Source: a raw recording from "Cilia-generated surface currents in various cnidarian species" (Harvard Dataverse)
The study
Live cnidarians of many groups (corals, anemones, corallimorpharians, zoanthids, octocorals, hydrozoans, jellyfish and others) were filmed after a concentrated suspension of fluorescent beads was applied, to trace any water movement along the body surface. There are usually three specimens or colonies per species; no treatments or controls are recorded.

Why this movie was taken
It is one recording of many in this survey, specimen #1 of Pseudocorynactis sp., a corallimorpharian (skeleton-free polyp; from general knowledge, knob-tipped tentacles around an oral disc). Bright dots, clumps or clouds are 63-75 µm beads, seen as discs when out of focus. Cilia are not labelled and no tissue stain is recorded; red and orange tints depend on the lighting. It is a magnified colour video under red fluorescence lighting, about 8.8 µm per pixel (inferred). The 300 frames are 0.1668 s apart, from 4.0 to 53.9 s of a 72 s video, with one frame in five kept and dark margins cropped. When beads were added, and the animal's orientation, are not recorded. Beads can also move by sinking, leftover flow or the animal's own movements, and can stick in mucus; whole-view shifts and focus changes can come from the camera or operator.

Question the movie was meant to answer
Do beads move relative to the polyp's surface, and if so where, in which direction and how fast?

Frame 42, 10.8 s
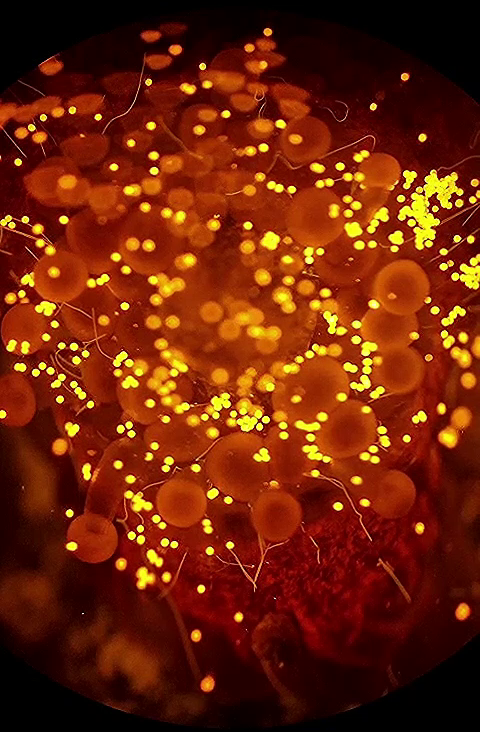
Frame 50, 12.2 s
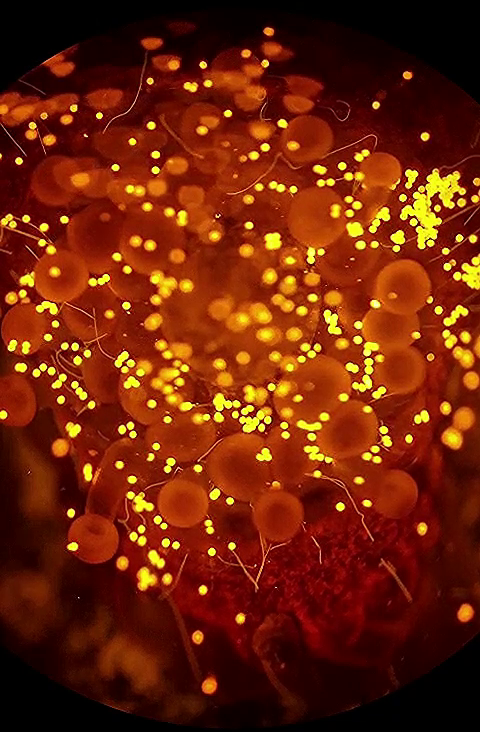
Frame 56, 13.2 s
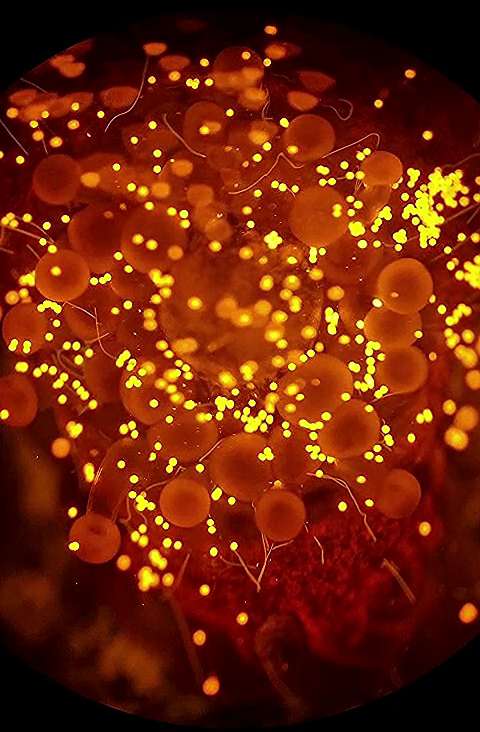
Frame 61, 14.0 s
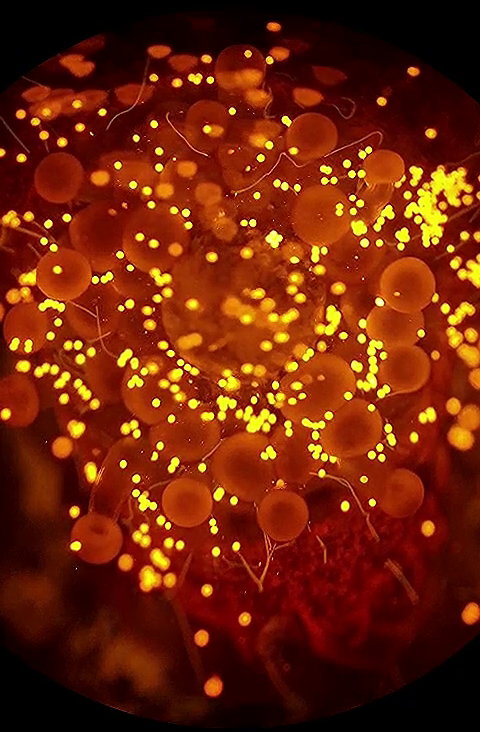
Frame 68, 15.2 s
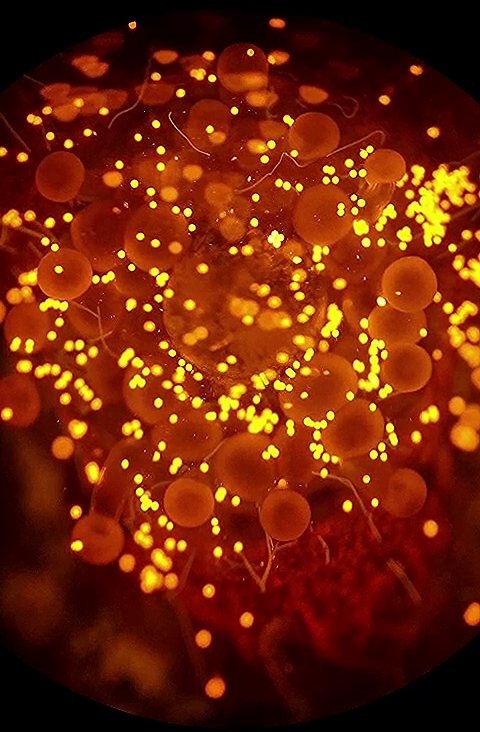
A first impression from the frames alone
Two beads on one acrosphere move apart in opposite directions, slowly at first and then faster. Seen: around 11-12 s two beads sit near the crest about two bead diameters apart. They separate slowly for about 30 s, then faster after about 45 s, ending roughly five bead diameters apart. One reaches the disc-side rim and the other shifts the opposite way. The notes treat these beads as stationary. Inference: cilia sweeping a whole acrosphere toward the disc would carry both beads the same way, so this favours beads rolling off an unstable crest, tip-to-base transport in all directions, or swelling of the acrosphere surface. Acrospheres could stay clear of inert particles by any of these routes.

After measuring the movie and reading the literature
Two beads on one tentacle knob slide apart
Two beads resting on one tentacle knob of a corallimorpharian stayed almost still for about 20 seconds, then crept apart in nearly opposite directions and stopped; the cause was not tested, and the simplest reading is that slightly heavy, loosely stuck beads slipped off a rounded knob.

No cause was tested: gravity direction, mucus and ciliary activity are all unrecorded. What is seen is one pair, on one knob, once.

A large tentacle knob (acrosphere) beside the oral disc carries two beads that move apart. Tracking them in the frame of the fitted knob outline removes camera shifts and knob drift. Spacing rises from about 131 um at 13 s to 198 um at 42 s and 352 um at 54 s, far above the 0.1 px jitter and third-largest of 279 neighbouring pairs.

The time course needs correction. The outer bead was still drifting into focus until about 13 s. From 20 to 42 s both were nearly still. Then the outer bead moved outward at about 7 um/s and the disc-side bead at about 15 um/s, and both slowed or stopped by about 52 s. The disc-side bead stopped at 0.57 of the projected radius, not the rim, beside a blurred newcomer that is clearly a different bead.

A single sweep toward the disc fits poorly: the outer bead moved about 160 degrees away from it. Swelling (radius +5%) and rigid turning fail as sole causes. Plain rolling fails too, because the bead on the steeper slope waited 20 s and then moved more slowly.

A final check covered other knobs in this movie. Of 8 beads on five knobs with usable outlines, 4 moved outward, 4 were held and none moved inward. One clear case rested near the crown of another knob, then slid up-right past the rim. Against this, two beads on a poorly fitted, excluded knob appear to shift inward. The other movies gave no repeat of a diverging pair: 0 of 2 knob pairs in one, none testable in the other.

My best inference, about 50%, is stick-slip: adhering, slightly heavy beads let go and slip down a rounded knob. The paper says beads are denser than ordinary seawater, sink below 1 cm per minute and adhere, and Stokes sinking is ample, although salinity adjustment weakens it. A mucus tug is next (about 18%), then tip-to-base ciliary transport in all directions (about 13%), which also predicts outward-only motion but not the held beads. Small specks drift steadily across the knob's projection with no event at 42 s, so the outer bead does not ride that flow; their height is unknown.

The source paper describes mouth-directed stellar currents for this species and, in passages read, nothing on knobs; its figures were not visible. Sliding and shedding of adhered particles is known in corals (PMC8795188). The event is real and minor.

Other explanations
1. Mucus strand or sheet tugging (about 18%). For: A and B start 2 s apart; B stops beside arriving bead D1; neighbouring bead C, outside the knob outline, starts at about 37 s. Against: no strand resolved; C starts 4-6 s earlier; the k3 bead slid alone at another time with no partner seen.
2. Ciliary tip-to-base transport in all directions (about 13%). For: 4 outward, 0 inward among 8 usable beads; k3 carries a bead from near the crown to the rim at about 14 um/s. Against: 4 of 8 held; long rests and arrest; unequal speeds; specks cross the knob's projection without diverging.
3. One-way ciliary or water sweep toward the disc (about 7%). For: source assigns this species mouth-directed currents. Against: A moves about 160 degrees from the disc's direction; k3 moves up-right while the disc lies right and down; two sharp specks drift steadily up-right at about 7-12 um/s with no 42 s event while A moves left; D1 moves up-image at about 22 um/s while B moves down. Speck and D1 heights are unknown.
4. Swelling as main cause (less than 3%): radius +5%, about 1 px of 18.
5. Rigid turning of the knob as sole cause (less than 3%): angle between beads rises from 38 to 71 degrees on a fitted sphere.
6. Bead swap or tracking artefact (less than 2%): B and D1 are seen separately.

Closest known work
Nearest opened: PMC13111671 (source, passages). Same species and beads; reports mouth-directed 'stellar' currents and bead adhesion. Left as new: outward, intermittent bead sliding on tentacle knobs, including one pair in nearly opposite directions.
PMC8795188 (opened, passages): Stylophora pistillata with PET microplastics; particles adhere, are trapped in mucus strands, and fall off passively by gravity and water motion. Same kind of process; different animal and scale, no tracking on tentacle tips.
PMC13319206 (opened, passages): black-coral cilia drive near-surface flow averaging 271-341 um/s; far faster, no divergence.
PMC7200650 (search listing only, not opened): ciliary vortices in the Porites boundary layer.

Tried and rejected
Unconstrained circle fits ran onto the disc edge and were replaced. Backward tracking of A before about frame 22 locks onto another bead, so it is not used. The pair survey is not restricted to knobs and is used only as background for the main movie. Knobs k10 and k11 overlap and fit poorly, so they are excluded although two k11 beads seem to go inward. Swelling, rigid turning, bead swap and plain exponential rolling were rejected as sole causes.
Raw-data handling: whole-view shifts (large frame difference at 59) precede the event and cannot change spacing; frames are not averaged for bead tracking; one frame in five is ample for about 0.2-0.4 px per frame. Projection foreshortens motion near the rim and hides depth, so it could not create the separation of two sharp beads but does limit speeds and the radial reading. The excerpt ends at 53.9 of 72 s, so whether motion resumes is unknown.

